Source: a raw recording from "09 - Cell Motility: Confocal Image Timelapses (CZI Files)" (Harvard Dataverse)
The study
Live cells carrying a constitutive red reporter were imaged hourly in hydrogels (3D culture inferred) under three conditions whose meanings are inferred from their names: Control (untreated), Stiff (gel stiffening) and CondMed (conditioned medium). Species, cell type and gel composition are not stated.

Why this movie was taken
It is one of many routine recordings (three gels per condition, three fields per gel, four sessions) made for cell tracking; it was not selected for what it shows. This is CondMed, gel 3, field 3. Left (grey): red reporter, maximum projection of 27 confocal planes (nominal step 5.67 µm), so depth is lost. Right: same signal in red over brightfield (middle plane only), used to track gel drift. Each panel is the same 639 µm field, 1.07 µm/pixel, 10x/0.30. 11 frames, 1 h apart, labelled hours 2-12; what hour 0 marks, and treatment timing and dose, are unknown. Contrast is fixed within the movie; the brightest parts saturate. Drift in xy and focus is uncorrected, and cells may enter or leave the imaged depth. Large round brightfield outlines are unidentified.

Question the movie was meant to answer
Do the cells move or change shape over these hours, and how, once motion shared by the whole field is discounted?

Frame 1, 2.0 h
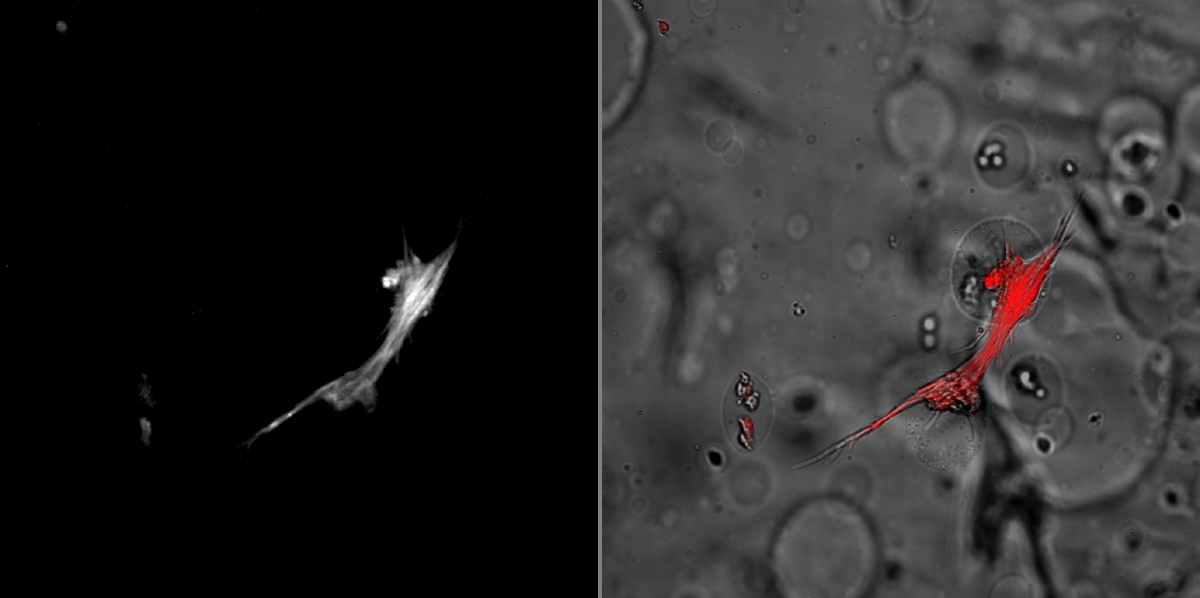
The system is a strongly elongated, mesenchymal-looking cell, or possibly two joined end to end, inside a hydrogel. In other 3D gels, such cells pull on the matrix through integrin adhesions linked to contractile actomyosin. They advance by extending one end, gripping, and releasing the other, and the gel must yield, be degraded or offer gaps. Conditioned medium carries factors secreted by other cells that could alter this balance. The recording asks whether the cells move or reshape under it, though one field cannot isolate its effect.

At 2 h the cell is already spread and polarised. Its reporter spans roughly 330 µm, and thin, nearly reporter-free brightfield threads carry both ends on to about 430 µm. A bright, thick upper body narrows to a dimmer, granular lower swelling, then to a long tapering process. That length and the two swellings make a two-cell pair plausible, but no boundary or nuclei settle it. Lengthwise striations suggest aligned cytoskeleton under tension, although the reporter's localisation is unknown. Fine spikes at both ends and along the flanks look like thin protrusions or retraction fibres; only later frames can tell which. The bright knob beside the upper body may be a bleb cluster or attached debris. Small reporter-positive clumps within an oval outline away from the cell are probably remnants of a dead cell.

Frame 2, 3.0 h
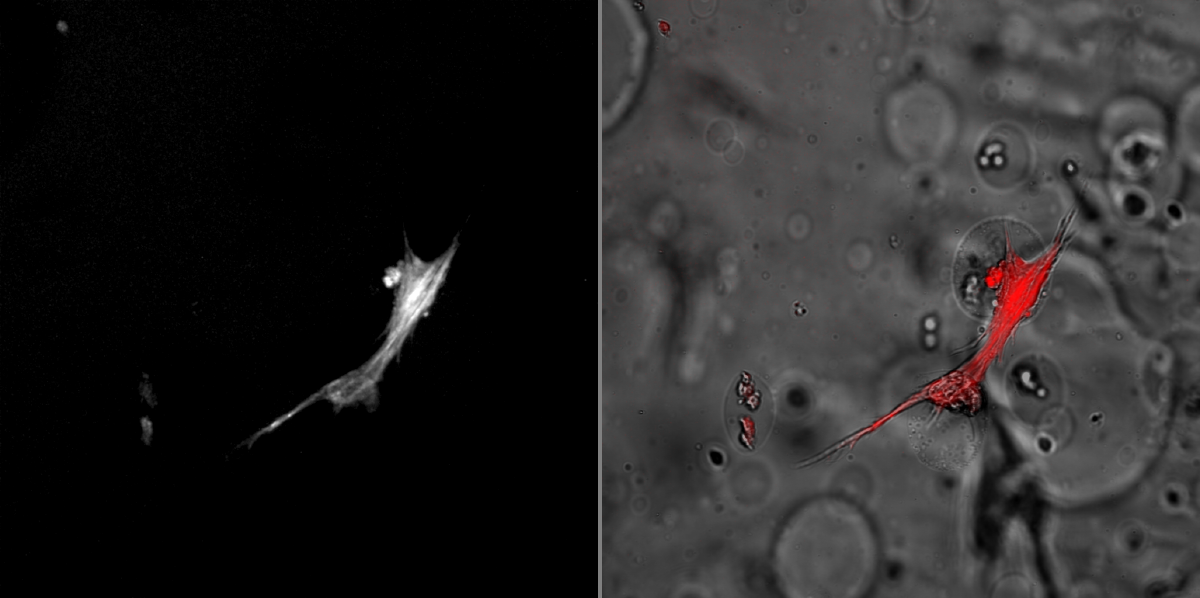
The cell remodels its upper end while the rest stays anchored, so this hour brings a local shape change and no clear migration. The base of the short upper spike broadens and fills with reporter as a rounded lump beside it flattens. It now forms a second horn, joined to the main upper process by a smooth, inward-curved edge. In strongly adherent cells, such arcs form where a contractile edge bundle balances cortical tension between two adhesions [PMC8391736], so the horn may be an anchor, though adhesions are not labelled here. Reporter reaches about 5 µm farther into the horn, along a thin brightfield fibre already present at 2 h, so the cell is probably filling an existing extension. The main process does not shorten: its reporter-bearing base gains a few micrometres, and its brightfield thread can be followed past a dark gel feature to at least its earlier reach.

The granular lower swelling and long lower process keep their places relative to the gel features, which hardly drift. The knob also stays beside the upper body with its lobed outline, which favours a stable attachment or debris over active blebbing, although hourly frames would miss fast bleb cycles.

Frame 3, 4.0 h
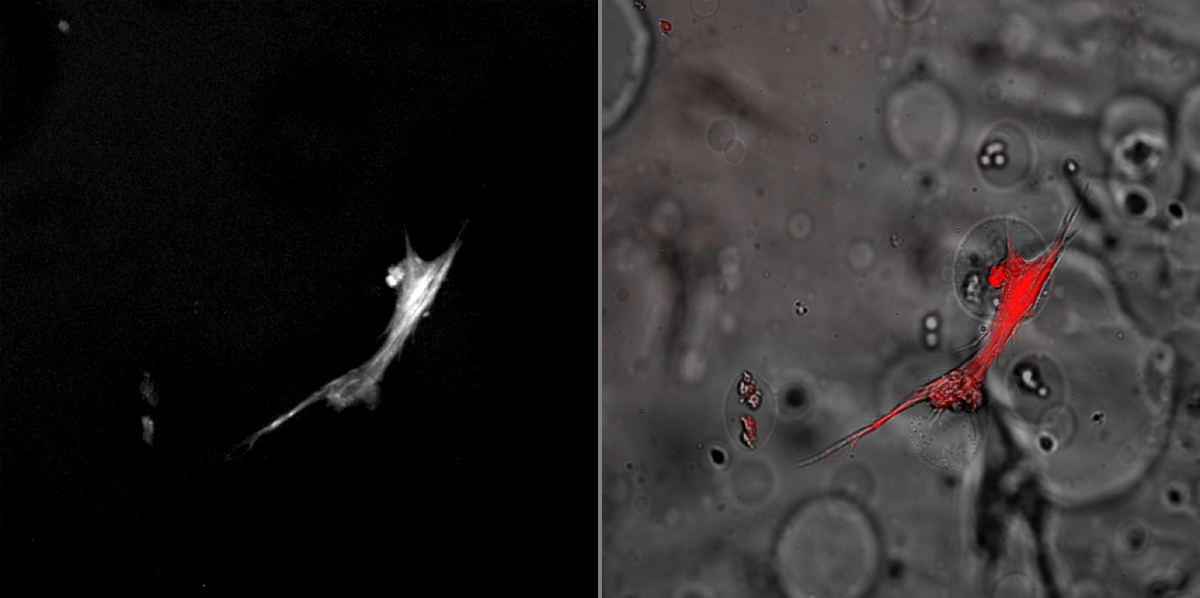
The cell stays anchored at both ends and fills the thin tips of its processes without migrating. The slender tip of the upper main process, only a broken trace of reporter at 3 h, is now a nearly continuous strand, and its base looks slightly fuller. Cytoplasm or cytoskeleton has probably flowed into an existing thin extension, but a mild rise in background signal could also make dim tips easier to see. The reporter trace ends at almost the same place in both hours, and the brightfield thread beyond it keeps its reach, so this is filling and not advance.

Near the end of the long lower process, a fine side branch changes course. In brightfield its outer part now curves forward alongside the main process, and a faint loop of reporter ends in a small spot there. The cell is probably repositioning this branch on the gel while the main process keeps its grip.

The second horn and its curved edge persist with little change, which supports a stable, tensed span between two anchors. The knob moves only with the small shared drift, again arguing against a vigorous bleb.

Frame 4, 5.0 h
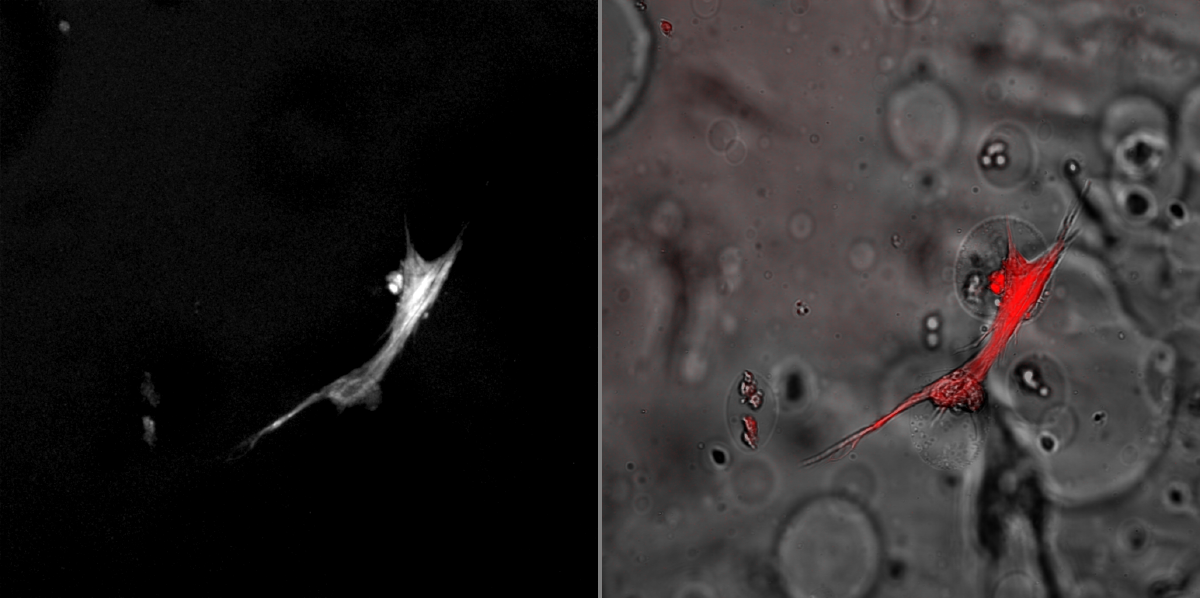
The cell pushes reporter farther into its second horn while staying anchored at both ends, so the hour again brings local shape change without clear migration. The horn's reporter-filled tip reaches about 10 µm farther than at 4 h, while the clumps away from the cell barely shift, so shared drift does not explain it. Because a thin brightfield fibre already ran along this line, cytoplasm is probably filling it, perhaps with local actin assembly. A small shoulder also appears on the flank between the horn and the knob. Over the same hour the faint reporter tip of the upper main process draws back by about 8 µm, so the two upper extensions change in opposite directions.

The curved edge between them stays put, and the striations still run along the body. The cell is therefore probably holding tension along its length as it probes the gel at this corner.

The knob shifts about 6 µm down the flank and its lobes rearrange, while a small bright spot on the opposite flank does not move. This weakens my view of it as static: it may be surface-attached debris being carried, or slowly changing blebs. The lower swelling and long process show no clear movement. Away from the cell, a dark, reporter-free, out-of-focus body, round since 2 h, shifts by about 11 µm and elongates to roughly 35 µm. It may be a second cell outside the imaged depth starting to spread.

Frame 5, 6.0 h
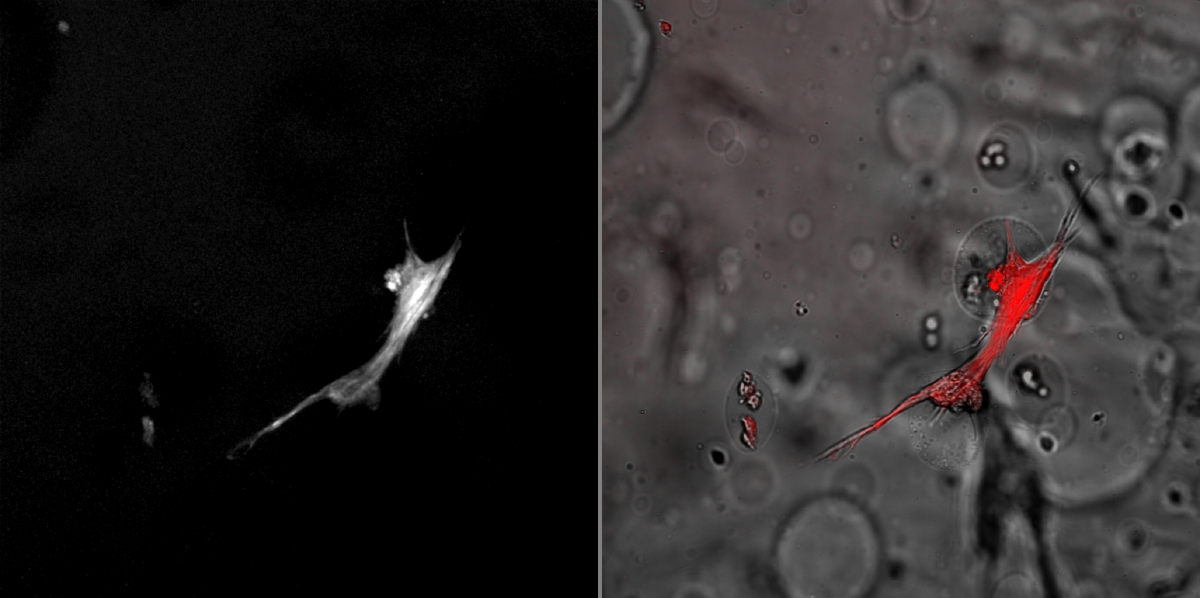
The cell now remodels both ends while its body stays anchored. The thin brightfield thread leading the upper main process reaches roughly 15 µm farther, although the reporter inside the process draws back slightly. The cell probably extends a fine membrane tip while cytoplasm withdraws behind it, but part of the thread could have entered the single brightfield plane.

At the far end of the long lower process, more reporter fills the side strand nearest the main process, which ends in a small pad about twice as bright as at 5 h. Cytoplasm or membrane has probably moved into this strand, perhaps as the cell tests a second grip on the gel, although a tip near the edge of the imaged depth could also brighten by shifting slightly. The process looks shorter in brightfield, but nearby gel features changed focus, so I do not read that as retraction. The lower swelling dims by almost a fifth, mostly along its lower margin, while the upper body barely changes.

The second horn fills more strongly along its length, although its faintest tip is level with or slightly short of its 5 h position. The knob breaks into more small lobes along the adjoining shoulder without travelling farther, so slow membrane remodelling becomes more plausible, though debris remains possible. Fine flank spikes keep their positions, which suggests persistent tethers. The dark out-of-focus body folds into a V and moves about 18 µm, which strengthens the case for a living cell.

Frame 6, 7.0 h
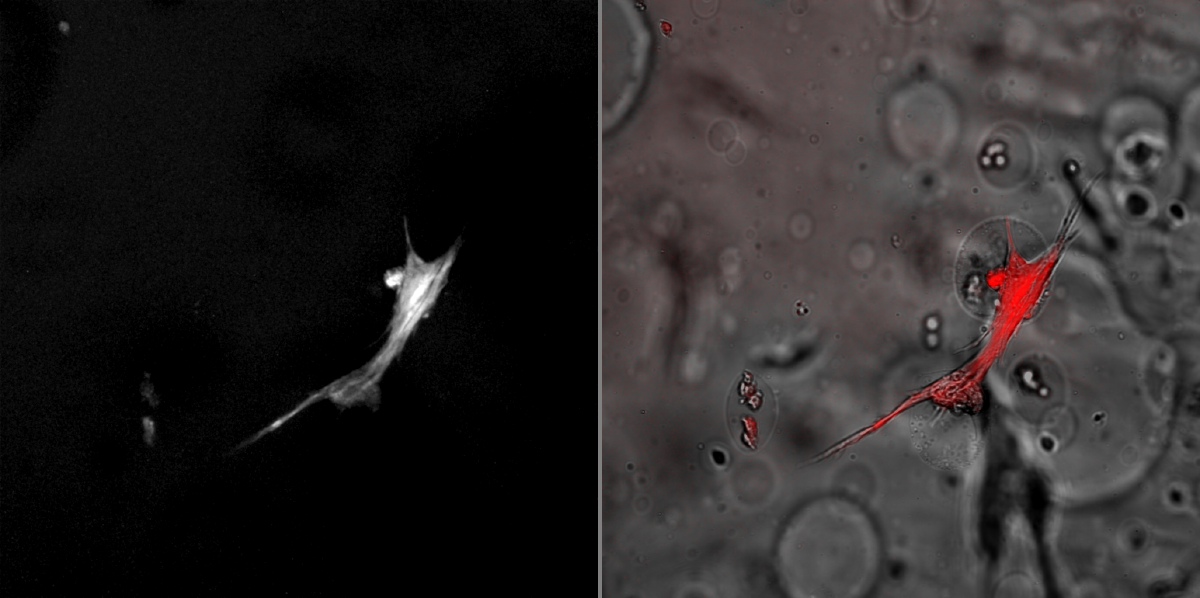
The cell empties its lower side branches within the hour, so the second grip I suggested at 6 h did not hold. The reporter-filled strand, its end pad and the neighbouring hook are gone, while the main process keeps its place and carries reporter along a straighter, single tip. In brightfield the inner, hooked branch is reduced to a stub, but an outer branch still leaves the process at its former place. Cytoplasm has therefore probably drawn back, leaving at least one thin fibre attached. A slight shift in depth could also dim a thin branch.

The knob gathers from scattered lobes into a compact, brighter mass on the same flank, again without travelling. Its changing outline favours slow membrane remodelling over inert debris, but loose debris being pulled together would look similar.

The second horn holds its length, the curved edge between the horns persists, and the body and lower swelling stay put against the gel features. The cell therefore fills and empties small extensions around a stable, probably tensed axis, without net migration. By contrast, the dark out-of-focus body unfolds into a bent bar roughly 65 µm long, the largest shape change in the field this hour; it resembles a cell spreading along the gel, though its identity is not shown.

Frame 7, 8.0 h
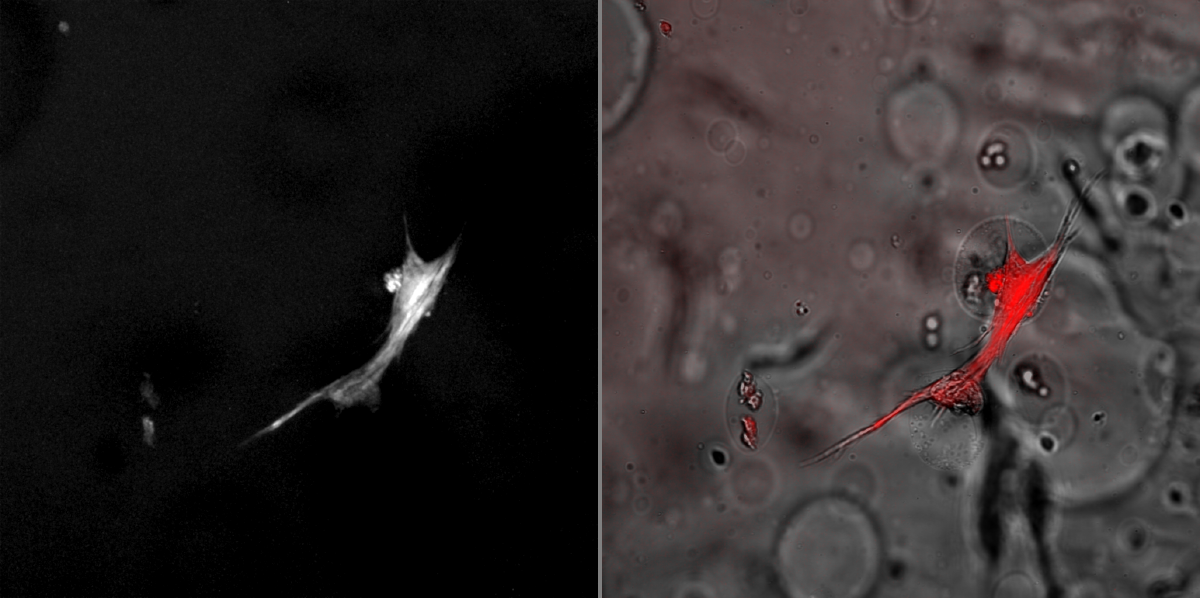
The cell keeps its anchored axis and changes little this hour, with no net migration. Reporter in the second horn stays at its full length and the curved edge holds. Beneath the lower swelling, reporter shows faintly farther along one pointed corner, but the fine fibres there have kept the same brightfield length since 2 h. The cell has therefore at most let a little cytoplasm into an existing tether, and the raised background haze may simply reveal it; I do not read a new protrusion.

The knob opens again into separate bright lobes at nearly the same place, so its compaction at 7 h was temporary. This reversibility fits slow membrane remodelling, but a tumbling cluster of attached debris would also fit.

The inner lower side branch is still missing in reporter and brightfield, which supports its withdrawal or folding back, while the outer one persists as a reporter-free fibre. The faint outer reporter trace of the main lower process looks shorter, yet its brightfield tip appears farther out and its bright internal spot stays put, so I infer no retraction or advance there. The dark out-of-focus body keeps lengthening, to roughly 85 µm, as a spreading cell might.

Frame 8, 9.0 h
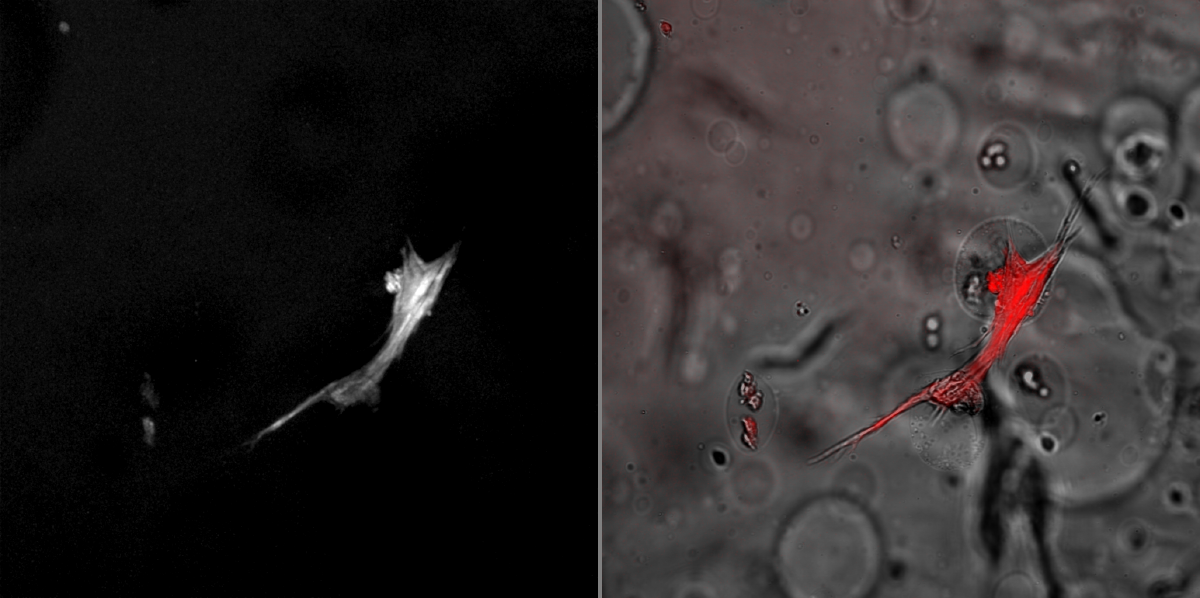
The cell pulls reporter out of its second horn, the largest change in its own shape so far, while its body stays anchored. The reporter-filled tip retreats by roughly 20-25 µm, leaving a short, forked stub, while the nearby gel features and distant clumps barely move. A brightfield thread continues along the horn's former line, so the cell probably withdrew its cytoplasm and left a thin, still-attached fibre. Weakened adhesion or increased local contraction could cause this; tilting out of the imaged depth is less likely, since the stub itself is reshaped.

The lowest point of the curved edge does not shift and the body does not recoil, so other attachments probably carry most of the load. Reporter at the base of the main upper process also draws back by about 6 µm, while its brightfield thread keeps its reach, so both upper extensions are emptying together. Near the end of the long lower process, the inner side branch reappears in reporter and brightfield at its former place, producing a fork; the main tip may draw back by 5-10 µm, a tentative change. The knob and swelling stay put, and there is still no net migration. The dark out-of-focus body is now a bent bar about 100 µm long.

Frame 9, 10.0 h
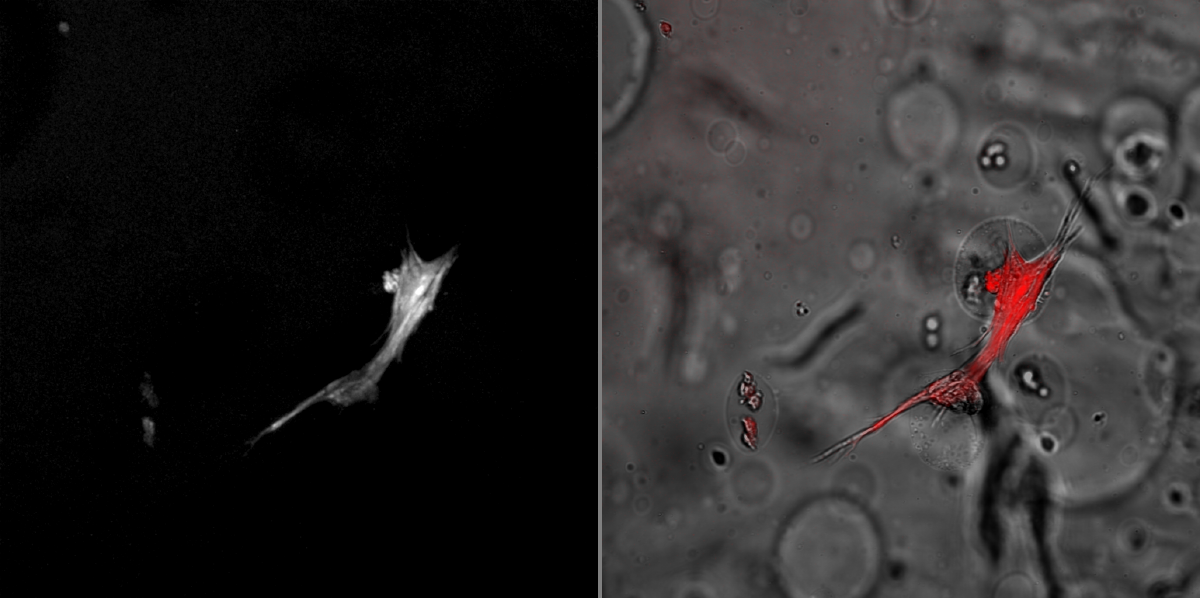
The cell partly re-extends its second horn, though only as a thin strand, while its body stays anchored and its lower swelling loses reporter. One prong of the 9 h stub lengthens by roughly 10 µm into a slender, slightly bent tip. The shorter prong beside it and the curved edge keep their places, so shared drift does not explain the change. It also appears against a darker background, so a brighter image is not the cause. Cytoplasm or membrane has probably moved back along the thread left at 9 h, which would mean that fibre still gripped the gel. The tip returning to the imaged depth remains possible.

The lower swelling's reporter falls by about a fifth and its lower lobe almost disappears from the signal, yet its brightfield outline does not move. Reporter in the upper main process falls by about a third above a thread that keeps its reach. The upper body dims only slightly, so cytoplasm may be draining from these regions, or they may be slipping out of the imaged depth.

The knob shifts by only about 2 µm and stays lobed. The lower side branch remains as a small fork, and the shorter brightfield outline of the long lower process coincides with a focus change. The cell therefore still cycles its side extensions without net migration.

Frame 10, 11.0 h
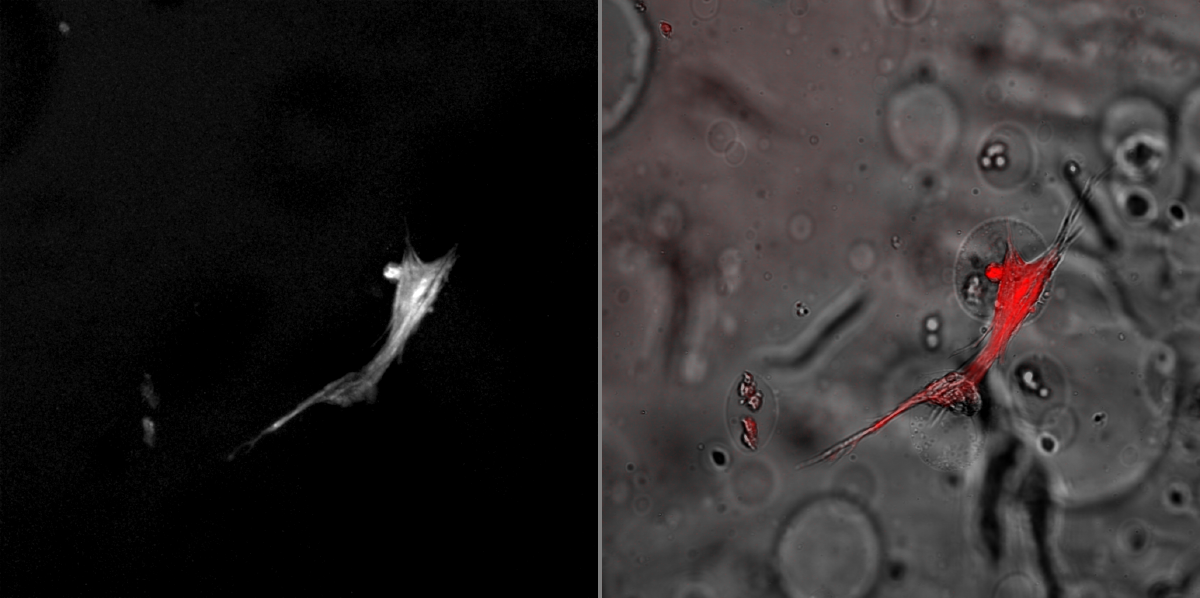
The cell refills the side branch at the far end of its long lower process, while the body and lower swelling stay anchored. Reporter appears about 20 µm beyond its 10 h end, not along the main process but in a side strand ending in a small bright pad, at the same site as the pad seen at 6 h. The branch fibres are also visible in brightfield, so cytoplasm has probably returned along a path the cell had kept. A slightly brighter background may help reveal it, but a distinct pad is more than a rise in haze. The main process's brightfield tip also reaches about 15 µm farther, back to roughly its 4 h position, though a focus change could produce this. The body does not follow, so this is reach without net migration.

The knob condenses into a compact, brighter mass and shifts about 10 µm up the flank toward the second horn, its clearest displacement so far, while adjacent flank spikes hold still. Slow blebbing or transport of attached debris could both explain this. The second horn's thin strand persists and reaches slightly farther, supporting the partial re-extension seen at 10 h.

